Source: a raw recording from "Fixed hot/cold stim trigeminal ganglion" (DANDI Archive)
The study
Two-photon calcium imaging in larval zebrafish while flowing water is warmed and cooled in a fixed sequence. Imaging targets the trigeminal ganglion, which holds the head's somatosensory neurons; the archive also names the lateral hypothalamus.

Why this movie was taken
One of several planes recorded in each fish, each with its own run; not chosen for what it shows and may be uneventful. Fish 42, 5 days old, nac -/-, Elavl3-H2B:GCaMP6s: neuronal nuclei brighten as calcium rises. The file name says 'vglut', possibly an unlisted second label. Single grey panel, one plane (index 3); neighbouring brain and ganglia may be included, and no structure is labelled. 198 frames, 0-1073 s, each averaging 13 raw frames (5.4 s), so brief events are blurred. Pixels 0.434 µm, field about 167 µm; smoothed, fixed contrast, no motion or bleaching correction. Sideways or depth shifts can mimic activity. Water: 24.5 °C at 0 s, 18.6 at 78, 25.4 at 114, 24.0 at 136, 30.7 at 172, 28.6 at 195, 33.8 at 227, 32 at 250-306, 18 at about 414-498, 25 at 541-626, 32 at 663-737, 25.2 at 807, 24.0 at 869, 18 at 922-971, 28.6 at 1007, 25.3 at 1052, 31.9 at 1073.

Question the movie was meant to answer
Does nuclear calcium signal in this plane change with water temperature, and if so in which cells and when?

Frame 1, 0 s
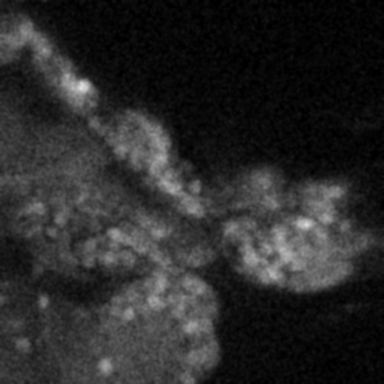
The most likely trigeminal ganglion here is the compact cluster of nuclei lying outside the brain, separated from it by a dark cleft, though no structure is labelled. Trigeminal neurons send one axon branch to free endings in the head skin and another into the hindbrain. In zebrafish and other vertebrates, temperature-gated channels, including TRP family members, depolarise some of these endings. The resulting spikes let calcium enter the soma and reach the nucleus, where H2B-GCaMP6s reports it slowly, over seconds. Packed nuclei along the brain edge and in the rounded lobe beside the cluster are probably central neurons, while the dim, even regions between them are probably neuropil, which holds few nuclei.

Cooling and warming steps will test whether separate neurons encode cold, heat or the change itself, and whether central cells follow. At 24.5 °C, before the first cooling, the system is near its starting state. A few nuclei stand out in the putative ganglion, along the brain edge and in the lobe, against many of moderate brightness. This unevenness could reflect ongoing activity, reporter level or depth of focus, and one frame cannot separate these. Brightness now is therefore a reference, not evidence of thermal responses.

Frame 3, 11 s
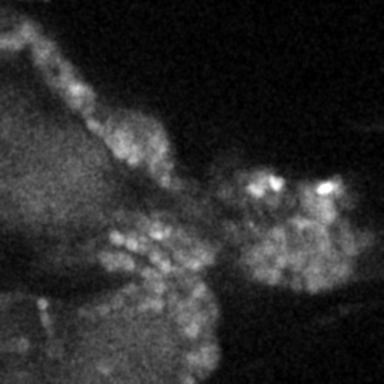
Three nuclei at the outer margin of the putative ganglion now outshine every other cell. Two sit together in the small lobe and one in the neighbouring projection. At 5 s those lobes were only moderately bright, so most of the rise came within one averaged frame, while most of the nearby ganglion stayed the same or dimmed. A few neurons firing bursts could raise nuclear calcium this selectively, but bright nuclei moving into focus would look similar.

The tissue has also moved in depth, by steps of similar size at 5 and 11 s. Nuclei at the lower end of the brain edge vanish, and even, neuropil-like tissue replaces scattered nuclei inside it. The brightest ganglion nucleus of the first frame fades too, so its dimming need not mean falling calcium.

The first frame is therefore a poor baseline for this plane. The water has cooled by only about 0.3 °C, to 24.2 °C, so cold is an unlikely trigger for the three nuclei, and thermal movement of the mount is an unlikely cause of the shift; the sample may simply be settling, which is a guess. If the three nuclei fade while their neighbours hold still, activity becomes the better explanation.

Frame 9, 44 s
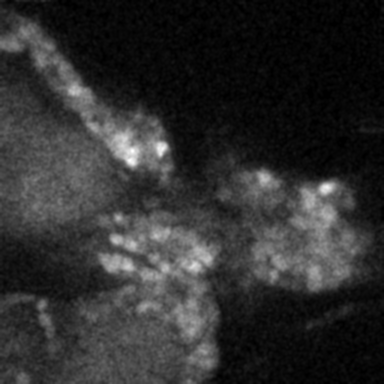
One putative ganglion neuron, in the outer projection, probably fired a second burst. Its nucleus had partly faded at 16 s and reached its neighbours' level by 22 s, rose at 33 s, peaked at 38 s and was fading at 44 s. Nearby nuclei barely changed during this second rise, so calcium entering during spiking explains it better than a shift in focus. That strengthens the activity reading for this cell's first flash. The bright pair in the small lobe faded by 16 s; one of the two brightened again, weakly, at 38 s together with the projection neuron, so the two may share a drive.

A probable central neuron in the lobe at the end of the brain edge also brightened from 33 s and peaked at 38 s. These cells might share an input, or coincide by chance. The water began its first steep cooling at about 30 s and was near 22.8 °C at 38 s, so these rises fit an early response to falling temperature. The projection neuron's earlier flash at 11 s, in nearly constant water, means spontaneous activity fits too.

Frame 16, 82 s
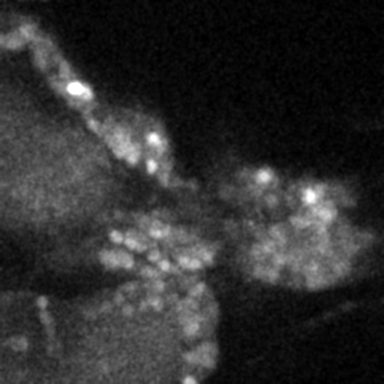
A few neurons raise nuclear calcium as the water cools, making them the first cold candidates. One probable central neuron in the brain-edge strip climbs from about 49 s to its brightest at 76-82 s, as the water nears 18.6 °C (78 s). Its rise began while surrounding tissue was steady, so sustained firing probably drives it. A putative ganglion neuron follows, rising at 71 s and peaking at 76 s. Cold-opened channels in its skin endings could do this; teleosts lack TRPM8, mammals' main cold sensor, so the transducer is uncertain. Cold also slows calcium clearance, but that should affect more cells.

Two nuclei appear in the brain-edge lobe by 82 s, but from about 71 s the tissue shifts in depth, revealing other nuclei at the lower brain edge, so focus may explain them and exaggerate the ganglion rise.

The lobe neuron that peaked at 38 s flared again at 49 s, after its apparent ganglion partner had faded, weakening the shared-input idea.

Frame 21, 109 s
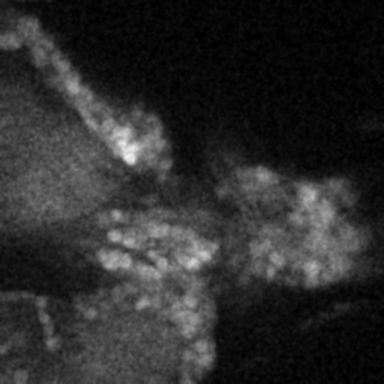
The cold candidates quieten as the water rewarms from 18.6 °C at 78 s toward 25.4 °C at 114 s. The probable central neuron in the strip dims steadily from 82 s and nearly matches its neighbours by 103 s. Such a smooth, roughly 20 s decline fits reduced firing followed by slow clearance of nuclear calcium, strengthening the activity reading. One cooling cycle cannot show that cold drove it.

The lobe pair and the brightest putative ganglion neuron lose most of their excess by 87 s, while the tissue around them keeps much the same layout. That favours brief calcium rises over the focus explanation I gave for the pair, though the drop is fast for this reporter.

A group of probable central neurons on the lobe's inner side gradually brightens from about 98 s, making them tentative warming candidates. However, new nuclei enter focus in the neighbouring cluster by 103-109 s, so a depth shift could contribute; repeated warming must decide.

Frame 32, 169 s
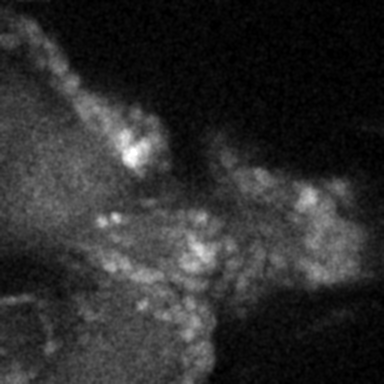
The tissue moves in depth roughly in step with the water, which is a serious confound for any thermal response here. Rows of nuclei in the central cluster fade by 120 s, just after 25.4 °C, return at 142-147 s after cooling to 24.0 °C (136 s), and are largely replaced by even, neuropil-like tissue by 169 s as the water nears 30.7 °C. Thermal expansion of the mount could move the fish this way, though that is a guess.

Two nuclei at the inner corner of the cluster, and the brightest outer putative ganglion neuron, rise and fall with these shifts, so they are poor heat candidates. The lobe's inner group stays bright through the 24.0 °C trough, which weakens my warming reading. Its extra brightness by 169 s could be a heat response or focus.

One nucleus in the lower compartment flashes at 120 s and dims by 131 s while its surroundings keep their layout. That probably reflects a brief burst, with no clear tie to temperature.

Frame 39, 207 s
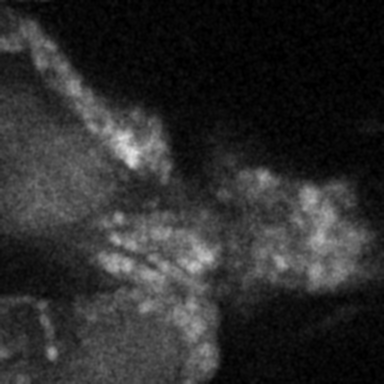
A group of putative ganglion neurons probably fires together at 180 s, when the water is still near 30 °C just after its first warm peak, the first heat candidates here. Two neighbouring nuclei in the main mass brighten strongly, with weaker ones toward its outer margin, and most of the excess is gone by 185 s. That is quick for this reporter, but the change is made of separate nuclei that all brighten, with none nearby dimming in exchange and the central cells unchanged, so shared calcium entry explains it better than a focus shift. Firing this brief would suit neurons that signal warming or adapt rapidly to heat.

Depth movement still dominates elsewhere. Nuclei in the central cluster change little while the water cools from 30.7 °C (172 s) toward 28.6 °C (195 s). Rows of nuclei then begin to replace the even, neuropil-like tissue by 196 s and are clear by 207 s, when the water is rewarming through about 31 °C. If heat expands the mount, as I guessed, the movement trails the water by perhaps ten seconds. The inner-corner pair fades as the rows return, which supports focus over heat coding in those cells. The ganglion group rises weakly at 207 s, but with the depth change this is less secure.

The lobe's inner group stays bright through the slight cooling, then loses some brightness by 207 s, leaving its heat response unproven.

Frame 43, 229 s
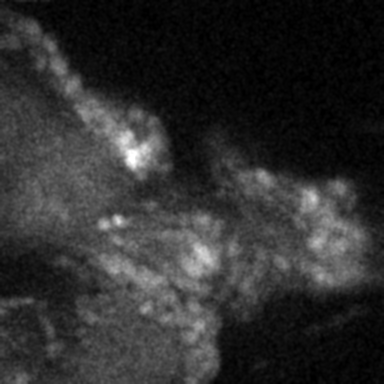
The same putative ganglion neurons probably fire again as the water nears its second, hotter peak. Two adjacent nuclei in the main mass, a third at its outer margin and a small one facing the brain flare at 223 s, at about 33.5 °C, in the same places as the group at 180 s, and most of the excess is gone by 229-234 s. Recurrence at the same sites in a second warming, while their neighbours do not dim, favours a heat response over nuclei crossing the focal plane. They fade while the water is still above 33 °C, so they may signal warming or adapt within seconds.

The rewarming toward 33.8 °C (227 s) also brings a depth shift, so the thermal expansion idea gains support, though its cause remains a guess. Rows of nuclei in the central cluster are still clear at 212 s, weaken from 218 s and largely give way to even, neuropil-like tissue by 229 s, much as near 30.7 °C. The inner-corner pair brightens as the rows fade, repeating its earlier behaviour and further weakening a heat-coding reading.

The lobe's inner group regains brightness from 218 s and is strongest at 229 s. A rise in two successive warmings fits heat-driven firing of central neurons, but the surrounding lobe changes layout too, so focus explains it equally well.

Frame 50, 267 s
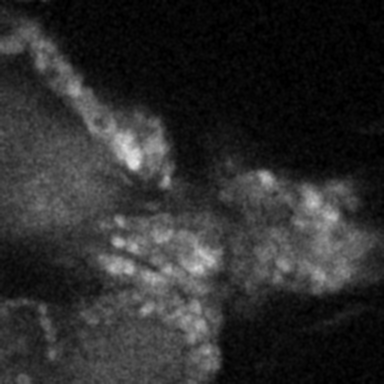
As the water eases from 33.8 °C (227 s) to 32 °C (250 s), the tissue again moves in depth. Rows of central-cluster nuclei return haltingly, partly at 234 s, weaker at 240 s and clear by 256 s, while the inner-corner pair fades. The arrangement then holds through 267 s at constant temperature, which fits thermal expansion of the mount, still a guess. The ganglion group that flared at 180 and 223 s stays quiet once the water is steady at 32 °C, which suits neurons that answer warming or adapt, though the depth change could also hide them.

The lobe's inner group keeps its bright core although the rows return, unlike at 207 s. That modestly favours sustained firing of central neurons in warm water over focus alone, though its outer arm dims by 267 s.

A nucleus in the lower compartment, at the end of the thin strand, flares at 251-256 s and dims from 261 s while the strand keeps its layout. It probably fired a brief burst, unlike a plateau-long heat response. An outer ganglion nucleus flares at 240 s and fades over the next ten seconds, a time course that fits one burst as the water starts to cool. A lobe nucleus brightens to a peak at 261 s and is lost by 267 s, too fast to tell a burst from movement.

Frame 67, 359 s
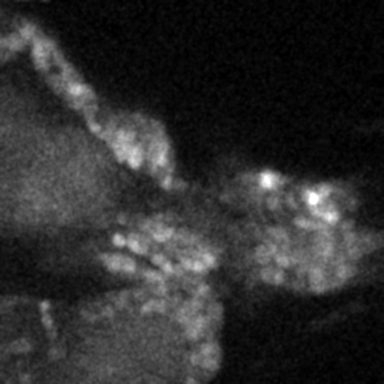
Two putative ganglion neurons are probably raising their firing as the water cools from 32 °C (306 s) toward 18 °C, expected near 414 s. The one farther from the brain stands out by 327 s, brightens again by 343 s and stays bright at 359 s, while its neighbours change little until 343 s. That staged, lasting rise fits calcium building in a spiking neuron better than a nucleus crossing focus. The neuron nearer the brain had already flared at 294-305 s, in steady 32 °C water, and eased back by 327 s; it then rises again, sharply, from 349 s as much of the tissue changes depth. Its activity is therefore not specific to cooling, and its later rise is less secure. The farther neuron responds while the water is still mild, about 30 °C, which could mean sensitivity to cooling itself rather than to absolute cold.

The lobe's inner group stays bright through the 32 °C plateau and until 343 s, then dims by 359 s. This fits heat-driven firing that ends on cooling, but the lobe's simultaneous layout change leaves focus as an alternative.

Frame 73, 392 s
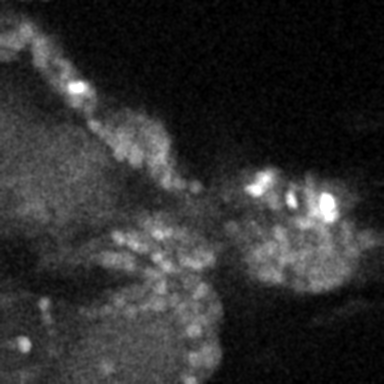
The approaching cold is probably recruiting putative ganglion neurons in sequence, which would fit cells with different thresholds, though slow tissue drift continues. A neuron between the two earlier responders emerges from about 370 s, brightens through 381 s and stays bright at 392 s, while the main ganglion mass changes little. This gradual, local rise favours calcium entry during sustained firing. The outer early responder fades by 381 s while nuclei beside it brighten to a peak at 392 s; adaptation and recruitment could explain this, but so could neighbouring nuclei exchanging focus. The neuron nearer the brain dims, then flares with an adjacent nucleus at 392 s, so its rise was not lasting.

A brain-edge strip neuron climbs from about 370 s to 392 s, probably the cell that rose during the first cooling. A second cooling rise strengthens its cold candidacy. The lobe's inner group keeps dimming, consistent with warmth-driven firing ending, but focus still contributes. A lower-compartment nucleus appears late, at 387-392 s, without yet showing a temperature link.

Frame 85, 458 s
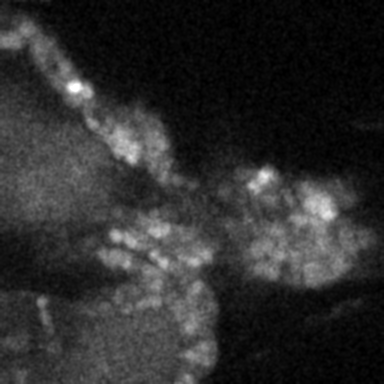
Putative ganglion neurons probably signal cooling more than steady cold: their calcium peaks as the water reaches 18 °C (about 414 s), then falls although the cold persists. The outer group is brightest at 414 s and fades stepwise to 458 s. The neuron between the groups dims from 425 s and is nearly lost by 458 s, while the main ganglion mass changes little. Adaptation of the skin endings or of spiking could cause this slow decline, but tissue drift may add to it. The pair nearer the brain breaks the pattern, with one nucleus dimming by 414 s and rebounding at 447 s.

The strip neuron fades more slowly and still stands out at 458 s, perhaps a more sustained cold response. Nuclei in the lower compartment, the central cluster and the lobe's tip peak between 403 and 425 s and fade by 436 s, so central cells may share the transient.

The lobe's inner group brightens again from 436 s in steady cold, so my heat-driven reading now looks unlikely; focus or temperature-independent activity fits better.

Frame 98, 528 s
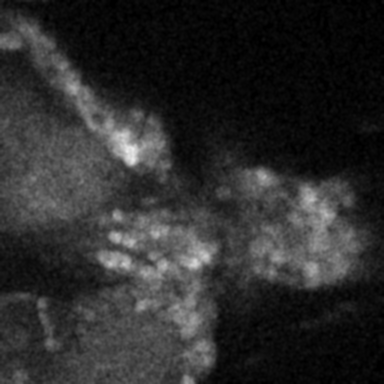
Cold-related activity probably keeps adapting while the water is still at 18 °C (to about 498 s). The strip neuron is still bright at 468 s, then dims from 479 s and has lost most of its excess by 490 s, before rewarming. This corrects my suggestion of a sustained cold response: it looks like a slower transient than in the putative ganglion, whose outer group also fades further from 479 s.

In the pair nearer the brain, one nucleus is lost by 468 s, while its partner stands out through 517 s and dims by 528 s, as the water should be warming toward 25 °C (541 s). That partner is now the best candidate for signalling steady cold, but slow drift in depth continues: a nucleus emerges in the central cluster's top row from 490 s, and the strip's layout has changed by 528 s. Focus could therefore mimic either decline.

The lobe's inner group stays bright through cold and early rewarming, again arguing against heat-driven firing.

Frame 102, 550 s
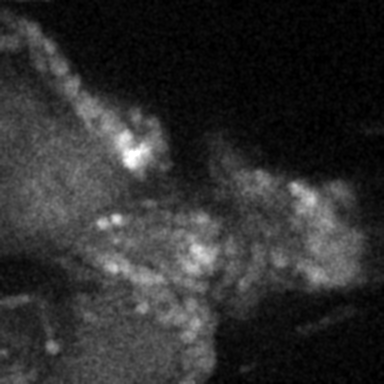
Two putative ganglion neurons flare together at 534 s as the water warms steeply through about 24 °C, making them tentative warming candidates. One is the neuron nearer the brain, the other lies deeper in the outer group; both fade over the next ten seconds. Only these two nuclei in the ganglion change, and none beside them dims, so brief firing fits better than focus for the flare itself. A flare on rewarming weakens my steady-cold reading of the neuron nearer the brain. A third nucleus between them brightens at 545-550 s.

Warming from 18 °C toward 25 °C (541 s) also moves the tissue in depth, so slower changes are not secure. Rows of nuclei in the central cluster weaken from 534 s and have largely given way to even, neuropil-like tissue by 550 s, while the inner-corner pair brightens from 539 s. The same exchange accompanied the earlier, hotter warmings, so the pair is probably following focus rather than signalling heat. The putative ganglion shifts too: its part facing the brain loses nuclei, and faint elongated strands of uncertain identity appear there.

The lobe's inner group brightens gradually to 550 s as its outline changes, leaving activity and focus unresolved.

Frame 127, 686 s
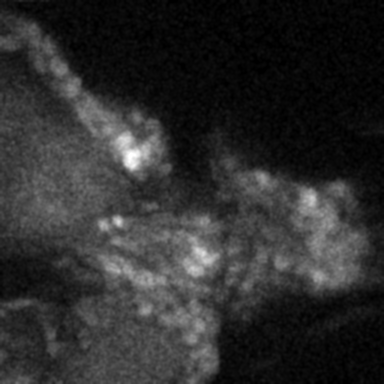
A set of putative ganglion neurons fires together, twice, as the water reaches 32 °C (663 s), the strongest heat response so far. Two neighbouring nuclei in the main mass, a weaker one at its outer margin and a small one nearer the brain flare at 664 s and lose about two-thirds of their excess by 670 s. The group flares again at 681 s and is back at its usual level by 686 s, with the water still near 32 °C. These are the same sites that flared at the warm peaks at 180 and 223 s, and they showed nothing during the intervening cooling, cold and 25 °C periods. Each time the nuclei only brighten, none beside them dims and the central cells hold still, so shared calcium entry fits far better than a focus shift.

Bursts that come and go on a steady plateau suggest neurons that fire episodically above about 30 °C or adapt quickly. In other work 31.5 °C is only mildly aversive to larvae (PMC12633415), so this need not signal pain. The channel is not reported here; heat-gated TRPV1 is one candidate.

Focus still affects other cells: the inner-corner pair dims by 621 s at a steady 25 °C and partly recovers by 664 s, so drift does not simply follow temperature. The lobe's inner group gains nothing at 32 °C, further weakening a heat role.

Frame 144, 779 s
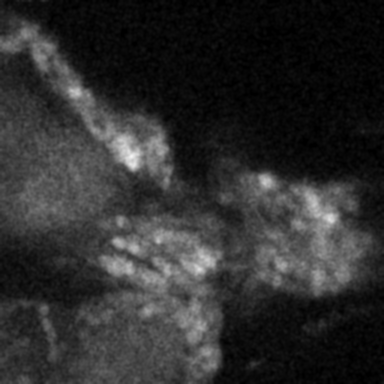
The end of the 32 °C plateau probably drives an outer putative ganglion neuron as the water starts to cool. Its nucleus, moderately bright during the plateau, jumps at 735 s as cooling is about to begin (737 s), is brightest to about 757 s, and is joined by neighbours at 763 s, near 30 °C. By 773 s it has faded and by 779 s a nucleus deeper in the mass stands out. It lies at nearly the same place as the neuron that brightened at 76 s and from 327 s, so it is probably one cell answering falling temperature while the water is still mild, though a jump this early could be spontaneous.

The heat group fires only weakly now: one of its nuclei flares at 714 s and again, faintly, at 746 s. Such waning on a steady plateau fits adaptation. Another nucleus, between the outer group and the brain, flashes alone at 719 s.

The neuron nearer the brain brightens by 730 s, before cooling, and stays bright to 779 s, so cooling did not start its rise.

Focus remains an alternative for slower changes. Central-cluster rows strengthen from about 719 s, still at 32 °C, and are sharp by 779 s as the inner-corner pair fades and ganglion nuclei replace the strands facing the brain. A strip nucleus standing out at 779 s may be the earlier cold candidate, but the strip's layout has changed too.

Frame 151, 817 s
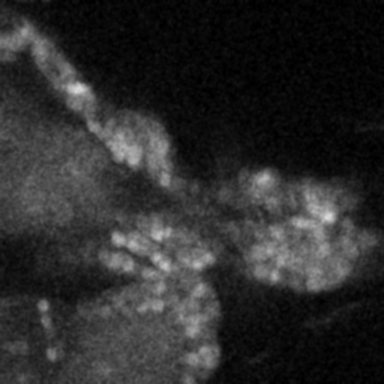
Slow depth drift accounts for most of this interval as the water cools to 25.2 °C (807 s), but one central neuron is probably answering the cooling. The strip nucleus climbs gradually through the descent, strengthens after 790 s and stays bright from 806 to 817 s. A third rise during cooling, in the same place to within about 2 µm, supports its cold candidacy, and at this mild temperature suggests sensitivity to falling temperature. However, the strip thins beside it, so focus could exaggerate the rise.

In the putative ganglion, the deeper nucleus stays bright throughout, consistent with sustained firing rather than a brief burst. The neuron nearer the brain holds until 806 s, then dims and blurs as the lower mass resolves into a compact, rounded cluster; focus probably drives that loss.

The lobe's inner group dims from about 806 s while its tip becomes clearer, again pointing to drift. The nucleus at the end of the lower-compartment strand flares at 812 s and weakens by 817 s. It resembles the earlier flare in warm water, so temperature is an unlikely common cause.

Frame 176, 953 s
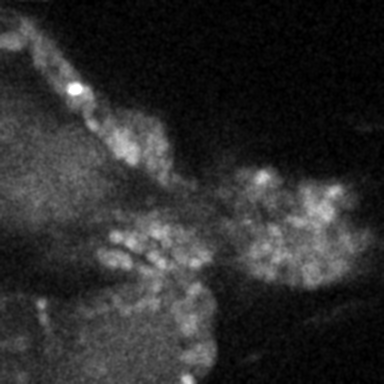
The renewed cooling to 18 °C (922-971 s) probably drives the strip neuron hard, giving the best evidence yet for a cold-responsive central cell. Its nucleus eases to a moderate level by 861-882 s, around 24.0 °C (869 s), then leaps to intense brightness by 904 s, near 20 °C and before the cold plateau, and stays so at 953 s. The strip around it changes far less, so sustained firing fits better than focus. A fourth rise during cooling strengthens its candidacy; 953 s is too early to test its earlier slow adaptation.

A nucleus in the lower compartment brightens at 920-937 s, as the water reaches 18 °C, and then fades in steady cold. It sits where one flared strongly at 392-419 s on the previous approach to 18 °C, so it is a second central cold candidate, one that adapts faster. Another lower-compartment nucleus flashes at 904-910 s without an established link.

The putative ganglion neuron nearer the brain also brightens from 910 s through 953 s, reviving its steady-cold candidacy, though it has flared in warmth. An outer ganglion nucleus flares at 948 s, after 18 °C was reached, and is dimming by 953 s.

The inner-corner pair and the lobe's inner group brighten at 882-910 s and fade by 953 s as strands facing the brain come and go, so depth movement probably explains them.

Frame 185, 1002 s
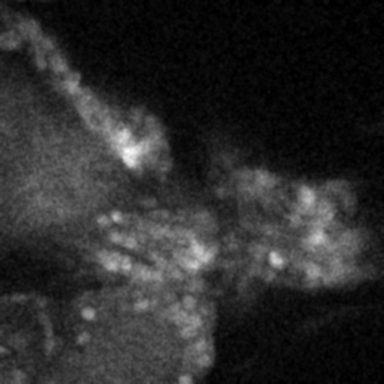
The strip neuron and the putative ganglion neuron nearer the brain probably reduce their firing as the water leaves 18 °C (after 971 s) and warms toward 28.6 °C (1007 s). Both nuclei stand out through 970 s, then dim together, the strip nucleus clearly by 980 s and the ganglion nucleus by 986-991 s. The surrounding tissue keeps its layout to 991 s, so slow clearance of nuclear calcium explains this better than focus and strengthens both cold candidacies. Adaptation remains possible in the strip neuron, whose fading in the earlier, longer cold began about as long after 18 °C was reached.

At 991 s, two nuclei at the inner end of the central cluster's top row brighten for one averaged frame, perhaps an early warming response.

At 1002 s two members of the putative ganglion's heat group flare, one in the main mass and one in the part facing the brain, at only about 27.5 °C but during the steepest warming of the recording, about 0.4 °C per second. Both sites flared together at 664 s, and none of their neighbours dims, so a response to rapid warming is likely although the tissue is shifting in depth. A new nucleus in the lower compartment and the brighter inner-corner pair and lobe group are less secure, because they appear with that shift.

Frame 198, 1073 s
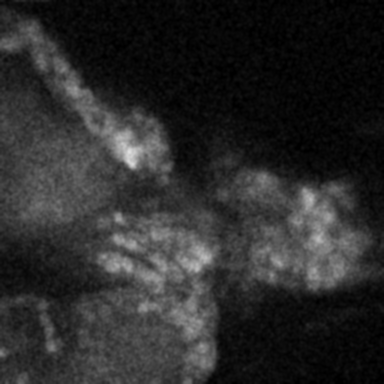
Depth movement dominates the final cycle, though brief firing continues in single cells. Rows of central-cluster nuclei weaken by 1013 s, after 28.6 °C (1007 s), stay weak through cooling to 25.3 °C (1052 s), then return at 1062-1073 s although the water is rewarming to 31.9 °C. The inner-corner pair does the reverse, staying bright to 1051 s. This fits mount expansion trailing the water, still a guess, and the pair following focus.

The two ganglion nuclei that flared at 1002 s are back to their usual level by 1008-1013 s, while the water stays near 28.6 °C, as expected if they answered the fast warming rather than the temperature, although the continuing shift would dim them too. A ganglion nucleus and one at the lower end of the central cluster each flash at 1046 s, during mild cooling near 26 °C; neither had done so in earlier coolings, so spontaneous bursts are likely.

The strip neuron does not clearly rise during this mild cooling, which may be too weak to drive it, or the warm layout may hide it. It remains the best cold candidate across the recording. At 31.9 °C, in the last frame, one nucleus of the ganglion's heat group brightens modestly and the others do not, so this is at most the start of a response; the recording ends as the water reaches that temperature.

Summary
Trigeminal neurons sense temperature through free endings in the head skin and relay spikes to the hindbrain. H2B-GCaMP6s reports those spikes slowly, as nuclear calcium. Different cells brightened with cooling and with warming. Putative ganglion neurons brightened in sequence from 327 s as the water left 32 °C, peaked between 392 and 419 s near 18 °C, then faded by 458 s in steady cold, suggesting adaptation. A probable central neuron in the brain-edge strip rose at 76-82, 370-392, 806-817 and 904-953 s, fading during the long cold (474-490 s) and near the end of the last cold (980 s). A lower-compartment nucleus flared at 392-419 and 920-937 s, after a faint rise near 98 s. Another set of ganglion nuclei flared together at 180, 223, 664 and 681 s, always at 30 °C or above.

The tissue also moved in depth with temperature, after settling in the first half-minute. The layouts at 169 and 686 s (warm) nearly match, while 392 s (cooling) resembles 0 s. The lobe's inner group and inner-corner pair belong to the warm layout, so their brightness is probably focus. At 1073 s the layout is mixed.

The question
Yes, in a few cells. For cooling, nuclear calcium rises in several putative ganglion neurons, the strip neuron and the lower-compartment neuron. The 0 and 392 s frames have similar though not identical layouts, yet the strip nucleus and three outer ganglion sites are far brighter at 392 s. The strip neuron shows nearly the same time course in two neighbouring planes recorded in separate runs from this fish, which a focus effect in one plane would not explain. For warming, a fixed set of ganglion nuclei flares near each of the three peaks that exceed 30 °C and is held for several frames, with a weaker partial flare during the fast rise at 1002 s and none in the cold or at steady 25 °C. In these flares the nuclei only brighten, neighbours do not dim and the central cells hold still, and the neighbouring plane shows flares at the same place in its own warm periods (212-234 and 670-703 s). Cold still brings the tissue toward the plane where the cold cells are seen, so their absence in warm frames does not prove silence. All this comes from one fish.

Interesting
1. Ganglion neurons brighten one after another during cooling, then fade in steady cold. One outer site does so at the first cooling, from 327 s and again at 735-763 s, near 30 °C. They may have different thresholds and signal falling temperature more than cold itself. Moderate confidence in the activity, low in the coding. Volumetric imaging during cooling ramps of different speeds and depths would test this.

2. The strip neuron rises during four coolings, including a mild one at 806-817 s, at the same place within about 2 µm, and outlasts most ganglion activity. It may integrate cold input centrally. High confidence that it is active, moderate that it is one cell, low that it receives trigeminal input. Recording it before and after ganglion ablation would test the last.

3. A fixed group of ganglion nuclei flares in brief bursts when the water passes about 30 °C, twice at 664 and 681 s, then weakens on the plateau; two of them fire at 27.5 °C when warming is fastest. They may signal warming, or adapt quickly to heat. High confidence in the activity and its link to warmth here, low in rate coding or mechanism. Heat steps against slow ramps to the same temperature would separate rate from level. Zebrafish TRPV1 is heat-gated (PMC8857925), whereas ganglion neurons lacking TRPA1b still answer noxious heat (PMC12633415), so loss of TRPV1 is the first test.

